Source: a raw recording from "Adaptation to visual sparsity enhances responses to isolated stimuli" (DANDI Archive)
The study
The authors image genetically targeted neurons of the motion-vision pathways in the optic lobe of living, head-fixed Drosophila by two-photon microscopy while the fly views light and dark patterns. They ask whether and how these neurons adapt to stimulus sparsity, that is, whether contrast changes are rare and isolated or dense.

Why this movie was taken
It is one of many recordings, of several cell types, and was not chosen for what it shows. Mi1 neurons (ON-pathway medulla cells) of a female, 2-7 days old, express GCaMP6f (brighter = more calcium; listed genotype +;UASGC6f;R19F01). One optic-lobe plane. Top: fluorescence. Bottom: difference from each pixel's median in the clip (grey none, white brighter, black dimmer). First minute (0-59.69 s) of 7 min; 195 frames, each averaging 4 raw frames, about 0.31 s apart at the stated 13 frames/s (the file also carries a conflicting rate of 3). Background subtracted, smoothed, fixed contrast; motion correction by the authors only, bleaching not corrected. Speckle is photon noise; paired black and white edges may be tissue motion; faint stripes may be stray stimulus light. Stimulus identity, stimulus times and spatial scale are not recorded; orientation may be rotated or mirrored.

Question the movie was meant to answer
Does calcium in Mi1 neurons change during visual stimulation, and if so when, where and in which direction?

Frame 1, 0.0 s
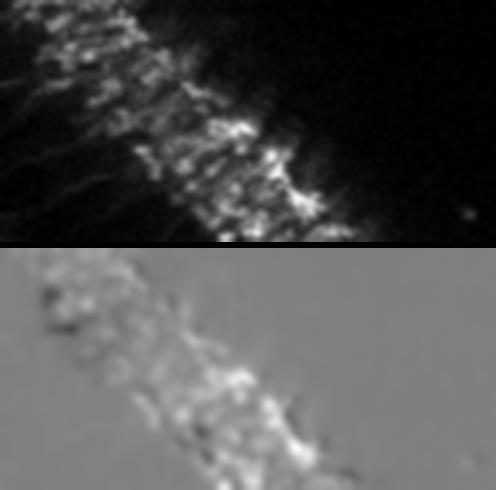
Mi1 neurons repeat once per visual column in the medulla, each sending a neurite down through the layers with tufts of arbor where it exchanges signals. From other work, photoreceptors drive lamina cells such as L1, whose glutamate inhibits Mi1. Light reduces L1 release, so Mi1 depolarises and calcium enters. GABA also shapes this ON response, which survives loss of the glutamate-gated channel from single cell types, so L1 is the main route but not the only one (PMC6845231). Mi1 then probably excites the direction-selective T4 cells with acetylcholine (PMC5435463). GCaMP6f follows that calcium, though more slowly than voltage. The experiment asks how this ON signal changes when contrast events are rare or dense.

Here the arbors of many neighbouring Mi1 cells form an oblique band of neuropil, with knots that are probably varicosities or branch tufts. Thin fibres leave one flank. They may be neurites running to cell bodies, but the frame does not settle which flank is distal.

The cells start with calcium apparently above their level for the clip: much of the band exceeds its median, most strongly in the arbors along the flank opposite the fibres. That could be a response to a stimulus or to the onset of scanning light, or reflect indicator not yet bleached. Dark edges beside bright ones suggest the tissue is also slightly displaced, so one frame cannot establish a response.

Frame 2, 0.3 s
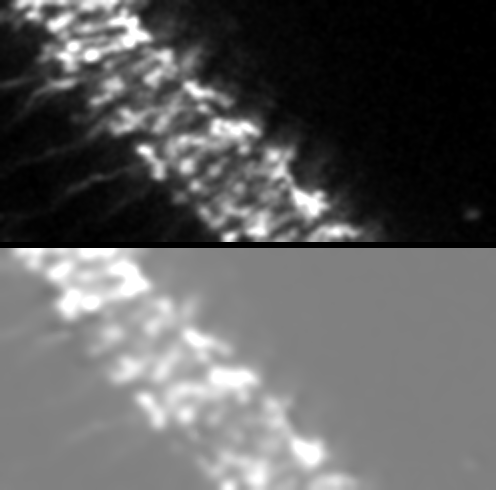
Calcium rises in many Mi1 cells within a third of a second, most strongly in the columns at one end of the band, where it roughly doubles. There, arbors on both flanks and in between brighten together, so the rise spans the sampled depth of those cells rather than one layer. The proportional gain falls off toward the other end, where a tuft on the flank opposite the fibres gains only about 5% because it was already raised, but nowhere does calcium clearly fall. The fibres also brighten, suggesting calcium, or depolarisation opening calcium channels, reaches them too.

Because neighbouring columns view neighbouring points in space, this gradient would fit a brightening that reached some columns earlier or more strongly, relieving their glutamatergic inhibition. The onset of scanning light remains possible. Tissue beyond the band stays dark, which argues against stray light. The same knots persist with slight displacement, so in-plane motion cannot explain the net gain, though a focus shift may contribute. Bleaching cannot cause this rise.

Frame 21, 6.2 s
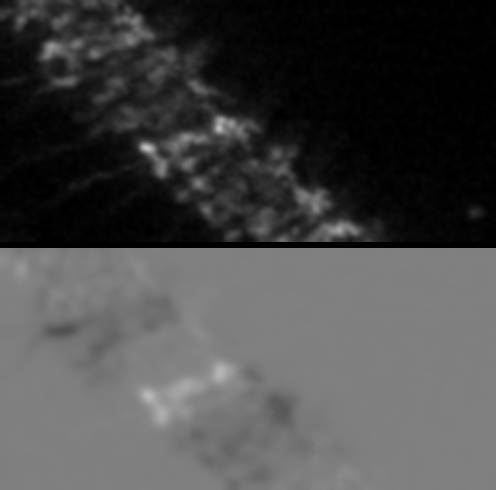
Mi1 calcium falls to a raised plateau, surges again across the band, then drops well below that plateau. The opening signal loses most of its gain within about 1.5 s and then holds nearly steady from about 2 to 4 s. Near 4.3 s the whole band brightens together on both flanks and at both ends, with no lag between ends of more than about 0.1 s, and most of that gain is lost within another second. A wide-field brightening relieving L1's inhibition of many columns at once would fit this second surge; shared network activity or a brief focus shift remains possible, and bleaching cannot produce it. The first rise may have a different cause, such as the onset of scanning light, because it decayed more slowly.

By 6.2 s the band is about 40% dimmer than on the plateau. Most columns sit near or below their medians, which darkness after the brightening could explain, since restored inhibition would reduce calcium entry. Arbors at mid-band, spanning from the fibre-side flank to the opposite flank, stay above. They probably belong to one column or a few neighbours, whose Mi1 cells may still be seeing local light. The dark streak near the fibres could be displacement.

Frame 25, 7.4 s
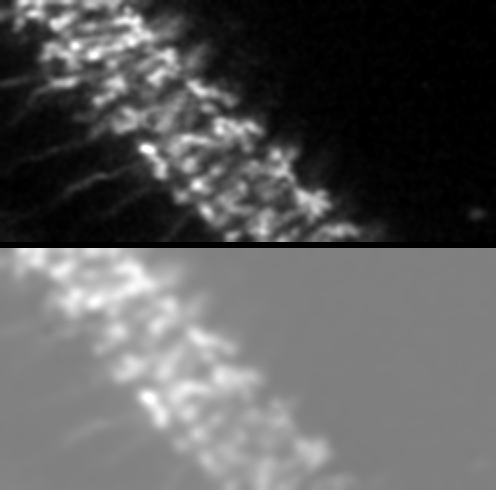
Mi1 calcium surges across the sampled band, led by the columns at the end away from the star-shaped tuft. After nearly a second of quiet, those far-end columns already lift above their medians at 7.1 s, while the tuft's end remains clearly below. During the quiet, the mid-band arbors that had stayed active slide toward their median, so the local response was probably fading. By 7.4 s arbors on both flanks and in between have risen, the far end to more than twice its median, while columns at the tuft's end have gained distinctly less.

This early start and graded gain would fit a bright edge entering the far-end columns' view first, relieving L1's inhibition of them before their neighbours. A wide-field brightening with weaker or slower responses at one end could look the same so far, and shared network drive isn't excluded. The fibres brighten too, some emerging from near invisibility, so calcium probably rises beyond the arbors. The knots keep their places while almost all gain, making displacement an unlikely main cause; a focus shift may still contribute.

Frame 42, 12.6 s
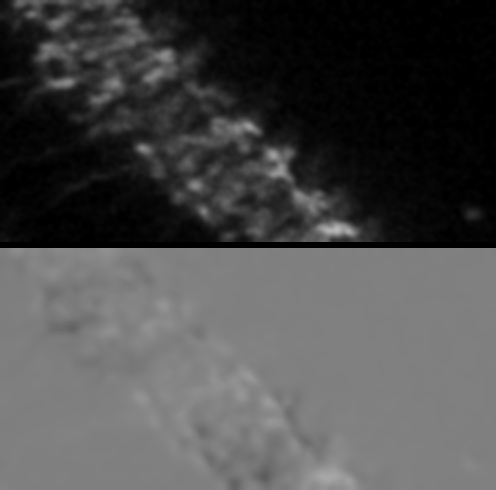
Mi1 calcium finishes crossing the columns, then clears. At 7.7 s the star-shaped tuft, its neighbouring cluster and the arbors at other depths beside them are still rising to their peak, while the end that led at 7.4 s has already lost much of its gain. A bright edge travelling along the columns, releasing each from L1 inhibition in turn, fits this order better than a flash seen by all of them together.

Most of the gain is gone by 8.3 s, so the excess calcium entry was brief, because extrusion and buffering can lower GCaMP6f signal this fast only once channels largely close. Either light soon gave way to darkness, or Mi1's response to a lasting step is transient; without stimulus times these look alike.

The decay is uneven. Arbors spanning mid-band from a bright knot on the fibre-side flank stay above median through 9.2 s. The star-shaped tuft rises and falls repeatedly, up to about half above its median, until about 12.3 s. The outermost fibre-free cluster rises by about half from 10.2 to 11.4 s, fades, and is raised again at 12.6 s. Different columns probably see different local light; dark edges nearby show slight tissue shift, but the cluster's gain persists after allowing for it.

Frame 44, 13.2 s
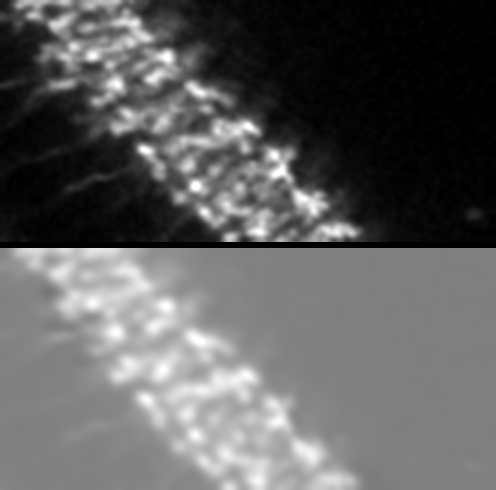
Mi1 calcium rises in sequence across the columns, this time from the star-shaped tuft's end. By 12.9 s, arbors there are already bright on both flanks and in between, while columns at the far end remain at or below their medians. By 13.2 s those late columns surge too; the cluster beside the tuft and the outermost cluster have begun to dim, whereas the tuft itself stays near its peak. The half-rise takes about 0.3 s to pass from one end to the other.

Because the columns map visual space, a bright edge sweeping across the eye, releasing each column from L1 inhibition in turn, would fit well; activity spreading through the network is less likely but possible. A single simultaneous flash fits poorly, and line-by-line scanning, which could shift only one of the four averaged raw frames, cannot explain so full an early response. The order is opposite to that at 7.4 to 7.7 s, so it is not a fixed delay between the two ends. Fibres brighten by 13.2 s, again suggesting that calcium rises beyond the arbors.

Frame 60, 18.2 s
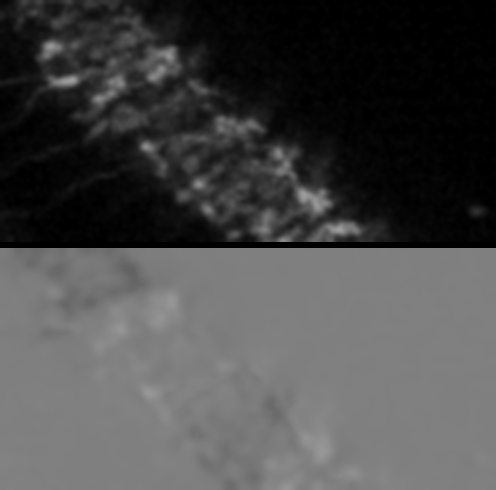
Mi1 cells clear most of the sweep's calcium by 14.2 s, then lose the rest over about three more seconds. The fall is uneven: a strip of arbors across mid-band is already near its median at 14.2 s, while columns on either side stay modestly raised. By 17.2 s the end that surged last has sunk slightly below median, perhaps because its columns see darkness and L1 inhibits Mi1 again, though slight displacement could contribute.

One event breaks this decline. From about 15.7 s the outermost arbor cluster on the fibre-free flank, at the end that led the last surge, gains calcium, nearly doubling its median level at 16.6 s; it has partly faded by 17.2 s and is near median by 18.2 s. Neighbouring tufts do not follow, so this is probably one column or a few seeing local light, not another sweep. The gain builds and fades over about two seconds and has no matching dark edge, arguing against displacement. The same cluster was raised between 10 and 12.6 s, so its columns repeatedly respond apart from the rest.

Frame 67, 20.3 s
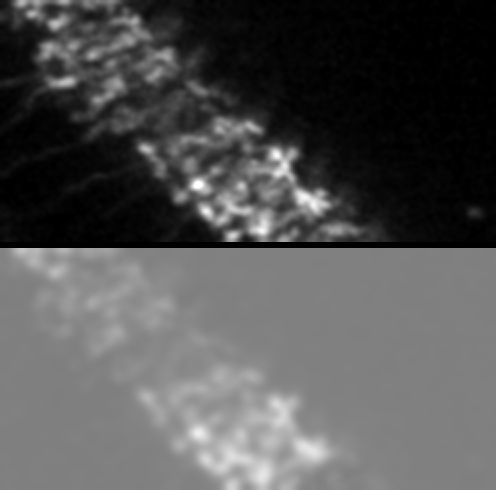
Mi1 calcium sweeps across the columns again, this time in the opposite direction to the 13 s surge. After near-median quiet, with only the star-shaped tuft and its neighbour modestly raised, the far end leads from 19.4 s and the whole sampled band is up by 19.7 s, most strongly at that end. By 20.0 s those columns have lost much of their gain while the opposite end peaks, and by 20.3 s both are falling. Two opposite orders argue against a fixed delay or one-way spread; bright edges moving in opposite directions, relieving L1 inhibition column by column, fit better.

Each region's fast fall suggests brief calcium entry. The mid-band strip gains less in absolute terms and is near median by 20.3 s, as after the earlier sweep, but its proportional rise is close to that of the tuft's end. It therefore probably holds fewer labelled arbors in this plane rather than weakly responding cells. The outermost fibre-free cluster barely joins, perhaps viewing elsewhere.

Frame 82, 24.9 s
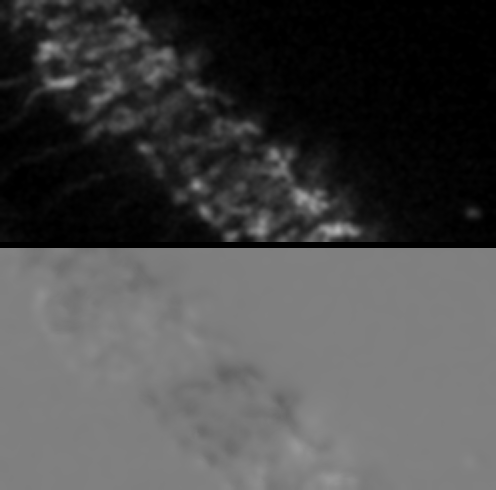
Mi1 cells finish clearing the sweep's calcium in the order they gained it. The columns that surged first are almost at their medians by 20.9 s, while those that surged last stay raised, most clearly in the star-shaped tuft, which reaches its median at about 21.5 s. This matching lag supports a brief calcium entry in each column in turn. The tuft and deeper arbors near it then brighten again at 22.2 s, to about 40% above the tuft's median, together with the outermost fibre-free cluster, and fade by 22.8 s. That small separate response, probably to local light, was not shared by the rest of the band. No further band-wide surge appears by 24.9 s.

The late-surging columns then sink slightly below median, across the interior and both flanks at 24.0 and 24.9 s. L1 glutamate released in darkness could be inhibiting these Mi1 cells and reducing resting calcium entry, although slight tissue shift or focus drift could contribute. The star-shaped tuft joins this dip, so its earlier prolonged activity was not a fixed property of that arbor. The outermost fibre-free cluster goes from below median at 23.4 s to modestly above by 24.9 s; local light is possible, but displacement is not excluded.

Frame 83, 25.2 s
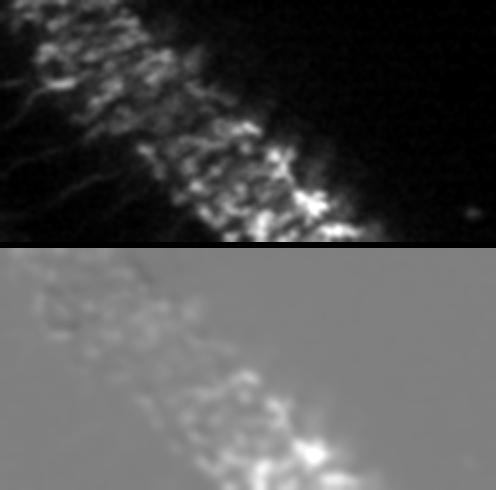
Mi1 calcium surges again, starting in the columns at the end that led the 13 s sweep. Within one frame interval, arbors on both flanks and in between brighten there, most strongly in the cluster beside the star-shaped tuft, the outermost fibre-free cluster and an interior arbor nearby. The gain weakens toward mid-band, and columns at the opposite end stay close to their medians. Such a gradient would fit a bright edge entering these columns' view first and relieving L1 inhibition there, but whether the rise travels on cannot yet be told; a local brightening would look the same.

The star-shaped tuft and much of the interior go from below median to clearly above it, as expected if darkness had been holding these cells down. The knots keep their places while gaining, so displacement is not the main cause. The outermost cluster's modest rise at 24.9 s now looks more like the leading edge of this response than tissue shift.

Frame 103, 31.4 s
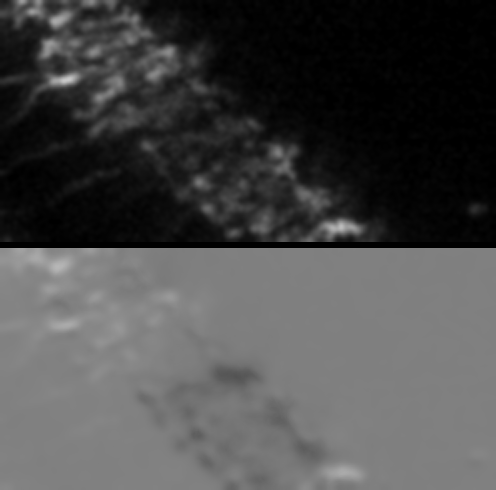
Mi1 calcium completes its passage to the far end, then drains. By 25.5 s the far-end columns, near their medians a third of a second earlier, surge on both flanks and in between to about twice that level, while the outermost cluster beside the leading end already fades. This supplies the onward travel missing at 25.2 s, so a bright edge crossing from the tuft's end, relieving L1 inhibition column by column, fits well. By 26.2 s most gain is gone, and at 27.4 s most columns sit below median, as if darkness let L1 inhibit them, though focus drift could contribute.

The outermost fibre-free cluster is the exception: it brightens from 27.1 to 28.0 s, returns to its median by 28.6 s, and rises again in smaller pulses near 29.5 and 30.8 s. Its calcium entry recurs, probably under changing local light.

At 30.5 s, a strip of arbors from the bright knot on the far end's fibre-side flank to the opposite flank is raised beside the darkened far end, with a sharp border along the columns' axis. By 31.4 s that end has risen too, from well below median, while columns beyond mid-band stay low. A bright edge or patch advancing across a few columns would fit; a whole-field flash or uniform bleaching would not.

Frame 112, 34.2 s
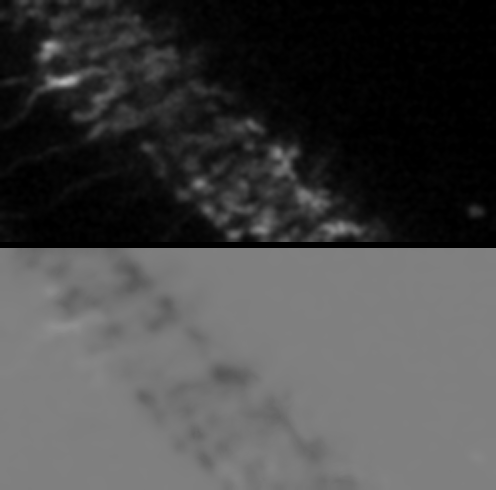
Mi1 calcium surges through the band from the far end. Those columns, already lifting at 31.4 s, peak at 31.7 s along with most of the band, while the cluster beside the star-shaped tuft and the columns around it go from below median to their peak only at 32.0 s, when the far end has lost about half its gain. The half-rise takes about 0.2 s to cross. A bright edge moving from the far end, relieving L1 inhibition in turn, fits better than a flash seen by all columns together.

The cells then fall out of step. By 32.3 s the extreme far end and the mid-band arbors near the star-shaped tuft are close to their medians, while a group next to the far end and the columns at the tuft's end stay raised. The outermost fibre-free cluster, active in pulses beforehand, gains only modestly and dips below median by 32.6 s, probably because its local light has ended. The star-shaped tuft brightens again at 33.2 s while arbors around it fade, so calcium entry there probably recurs. Near the far-end knot, a raised strip again borders darkened columns, as at 30.5 s, supporting column-by-column differences.

By 34.2 s most arbors sit at or below median, as if darkness had restored inhibition. The mid-band fibre-free cluster is dark before and after the surge, so focus drift may contribute.

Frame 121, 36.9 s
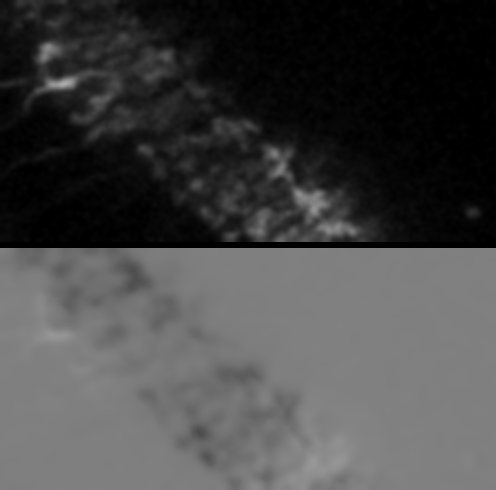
Mi1 columns now take in calcium a few at a time, with no band-wide surge. The outermost fibre-free cluster brightens by 35.1 s, and the star-shaped tuft peaks near 35.7 s with interior arbors at other depths, while the cluster between them stays low. By 36.0 s these gains are largely gone. The intervening cluster then rises, modestly at 36.3 s and clearly by 36.9 s, when the tuft is below median. Because this order skips a neighbour and returns to it, one smoothly moving edge fits poorly; separate local brightenings, each relieving L1 inhibition of a column or two, fit better. The tuft's shared rise with deeper arbors favours a whole-column response over calcium confined to one compartment.

At the knot end, darkened columns again border slightly raised ones from 35.1 to 36.3 s, probably a light–dark boundary in visual space. The tissue has shifted slightly by 36.9 s, explaining the knot's paired edges, but the intervening cluster itself gains brightness. Elsewhere, low calcium fits darkness-driven inhibition, though focus drift or bleaching may contribute.

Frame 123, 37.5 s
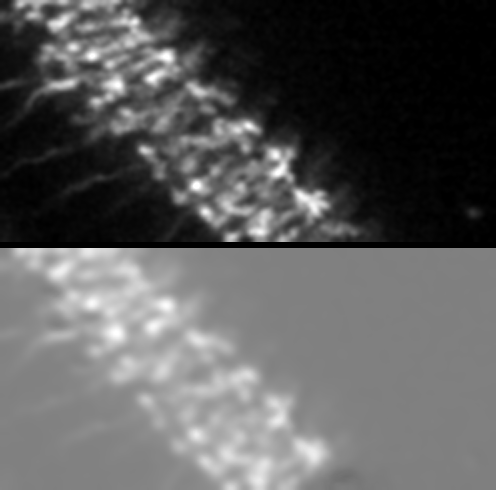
Mi1 calcium sweeps across the columns again, in the same direction as at 13 s. By 37.2 s the star-shaped tuft, its neighbouring cluster and the arbors at other depths beside them surge together; the gain fades through mid-band, and the far end, past the knot, stays below median. By 37.5 s that end surges on both flanks and in between, while the tuft and cluster have already dimmed. The half-rise takes about a third of a second to cross. A bright edge crossing the eye, relieving L1 inhibition column by column, fits better than a simultaneous flash. Most columns start below median, so the edge may end a dark period.

The cluster's rise at 36.9 s, which I read as a separate local brightening, may have been this sweep's leading edge. The outermost fibre-free cluster lifts only about a quarter above its median at 37.2 s and is below it by 37.5 s, so it barely takes part, perhaps because it views darkness elsewhere. Several fibres brighten by 37.5 s, suggesting calcium rises beyond the arbors. The strong surge shows that the columns that had been low could still respond, although it does not exclude focus drift or some bleaching from the low level beforehand.

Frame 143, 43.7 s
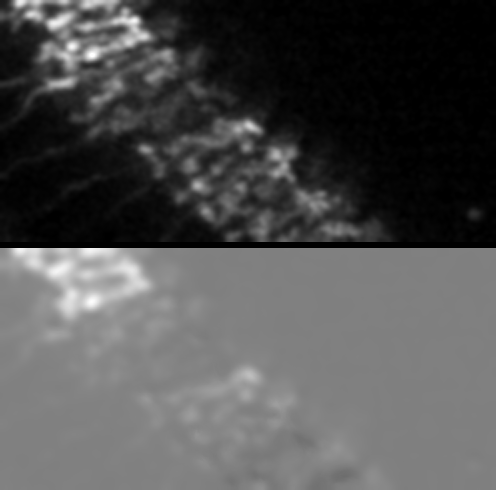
Mi1 columns at the far end, beyond the fibre-side knot there, now take in calcium strongly after seconds below median. Their arbors, lifting since 43.4 s, brighten on both flanks and at depths between, up to the same sharp border along the column axis that outlined this group when it was dark from 40.6 to 42.8 s. The columns beyond that border gain much less, and those at the star-shaped tuft's end remain near median, a gradient that would fit a bright edge entering the far end's view first and relieving L1 inhibition there. Mid-band arbors and their fibre-free cluster, also low beforehand, rise modestly ahead of some columns nearer the far end, so separate local light or unequal latencies may contribute. Focus drift or bleaching would not produce this rise.

Earlier, most cells cleared the 37.5 s surge within a second. The star-shaped tuft and nearby interior arbors stayed raised at 38.5 s. The far-end columns then brightened by themselves from 38.8 s, first next to the border and then beyond it, and faded by about 40 s while the rest of the band stayed low. These groups of columns probably saw separate local light between the larger surges. The tuft was slightly raised again at 41.5 s and below median by 42.8 s.

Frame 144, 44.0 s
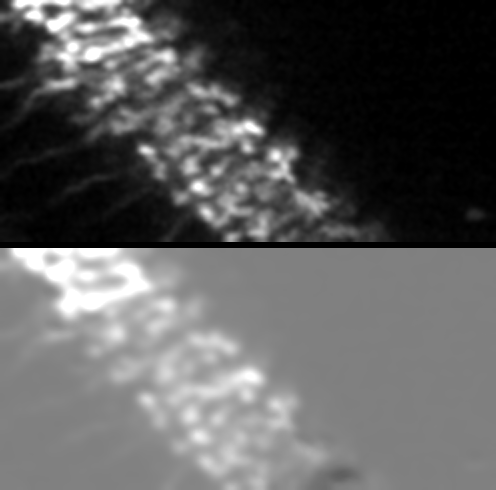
Mi1 calcium entry now spreads across most of the sampled columns and remains strongest at the far end, where the arbors rise further. The columns that had barely gained, between that end and mid-band, brighten on both flanks and at depths between, including a fibre-free cluster near its median one frame ago. The star-shaped tuft and the deeper arbors near it also rise. Their neighbouring cluster gains only modestly, and the outermost one dims below median.

This gradient fits a bright edge travelling from the far end, as at 20 s, and relieving L1 inhibition column by column. A single smooth edge is still imperfect, because some mid-band arbors rose before columns nearer the far end; patchy brightening or unequal latencies could explain that. The outermost cluster may not have been reached yet, or may view darkness. The knots hold position and several fibres brighten faintly, so displacement isn't the main cause.

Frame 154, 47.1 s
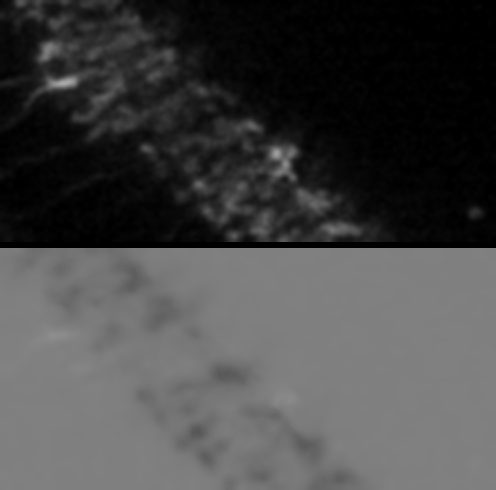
Mi1 calcium completes its passage along the columns, which supports a sweep from the far end. At 44.3 s the star-shaped tuft, the cluster beside it and arbors at other depths nearby reach their peak, while the far-end arbors are already falling; by 44.6 s both ends are losing calcium. The half-rise takes about 0.35 s to cross. The likeliest cause remains a bright edge relieving L1 inhibition in turn. The outermost cluster lifts only to its median at 44.3 s and drops below it again, so the edge probably did not brighten much of its view, rather than simply not having reached it at 44.0 s.

Clearance follows. Mid-band nears its median by 44.9 s and the far end by 45.5 s, while the tuft and interior arbors near it stay modestly raised, as expected for columns reached last. A few arbors at the extreme far end brighten at 46.2 s and fade by 47.1 s, probably under brief local light.

By 47.1 s many arbors on both flanks and between lie below median, consistent with darkness restoring L1 inhibition. Slight displacement or focus drift may contribute, particularly where the faintly raised tuft borders a dark edge.

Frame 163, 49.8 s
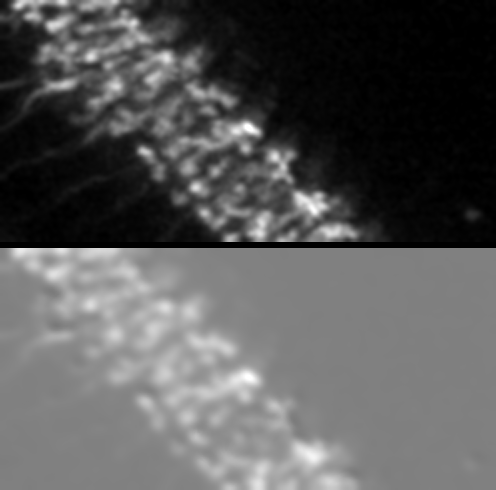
Mi1 calcium sweeps the band from the star-shaped tuft's end. At 49.5 s the columns beyond the tuft, including the cluster beside it, have already gained strongly and mid-band has begun to rise, while the far end is only at its median. By 49.8 s the far end surges on both flanks and in between, and the tuft's end has stopped rising. The half-rise takes about 0.25 s to cross, and a bright edge moving from the tuft's end, relieving L1 inhibition column by column, fits better than a wide-field flash. Most columns had lain below median for about two seconds beforehand, as if in darkness.

Columns that had been lowest gain strongly, including the mid-band fibre-free cluster, so these cells respond fully despite their low starting level; that does not by itself separate darkness from focus drift or bleaching. The outermost fibre-free cluster, which took little part in several sweeps, rises from far below median to about half above it. The star-shaped tuft gains least, perhaps because its calcium started nearer its median. Some fibres brighten faintly, and the knots largely keep their places, so displacement is not the main cause.

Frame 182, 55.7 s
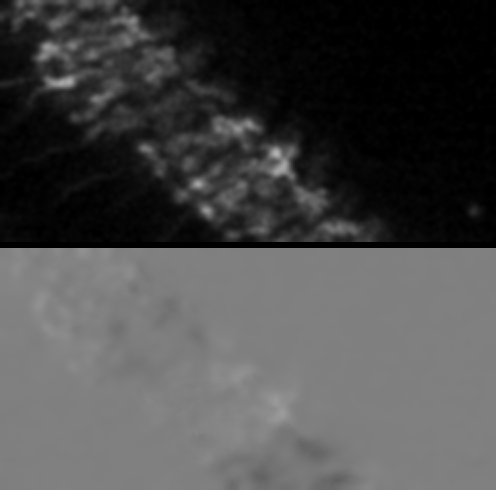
Mi1 cells end the band-wide calcium surge within a second, then respond again only in small groups of columns. By 50.8 s most arbors are at or below median. By 51.7 s the low spans both flanks and the interior, sparing mainly the fibre-side knot. Darkness restoring L1 inhibition would fit; focus drift could deepen it, but the recovery of many arbors by 55.7 s argues against bleaching.

Far-end arbors rise modestly from 52.9 s. The outermost fibre-free cluster brightens from 53.8 s, is strongly raised at 54.8 s and falls below median by 55.7 s, so its calcium entry is brief. At 54.8 s a strip from the mid-band fibre-free cluster to the fibre-side flank is up while the star-shaped tuft is low; by 55.7 s the tuft and arbors at other depths rise instead. The cluster between the tuft and the outermost one stays low. Separate local brightenings, each reaching a column or a few, fit better than one edge crossing all of them.

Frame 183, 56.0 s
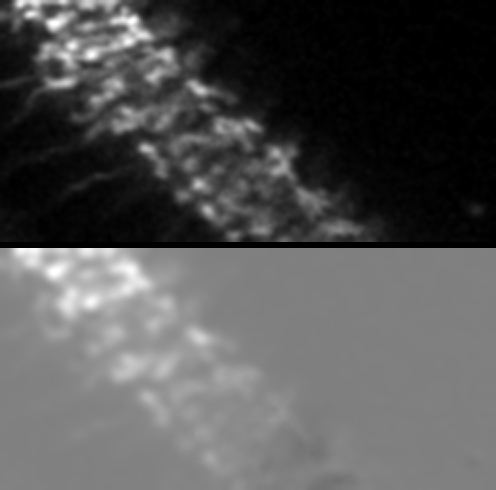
Mi1 calcium surges again within one frame interval, most strongly in the far-end columns. Their arbors brighten on both flanks and at depths between, up to the sharp border beside the far-end knot, while the gain weakens through mid-band. The star-shaped tuft keeps only the remains of its earlier local rise, and its neighbour and the outermost cluster stay at or below median. A bright edge entering from the far end and relieving L1 inhibition there would fit, as at 20 and 44 s, though its onward travel is not yet visible.

The timing strengthens this reading. Large surges have come about every 6 s since 7.4 s, and their leading end has alternated each time. The gap is slightly shorter after a far-end start, about 5.8 s, than after a tuft-end start, about 6.4 s. An edge or pattern moving back and forth, turning at points unequally far from these columns' view, would explain this better than spontaneous network activity, with separate local light between passes.

A fibre also brightens, so calcium probably rises beyond the arbors.

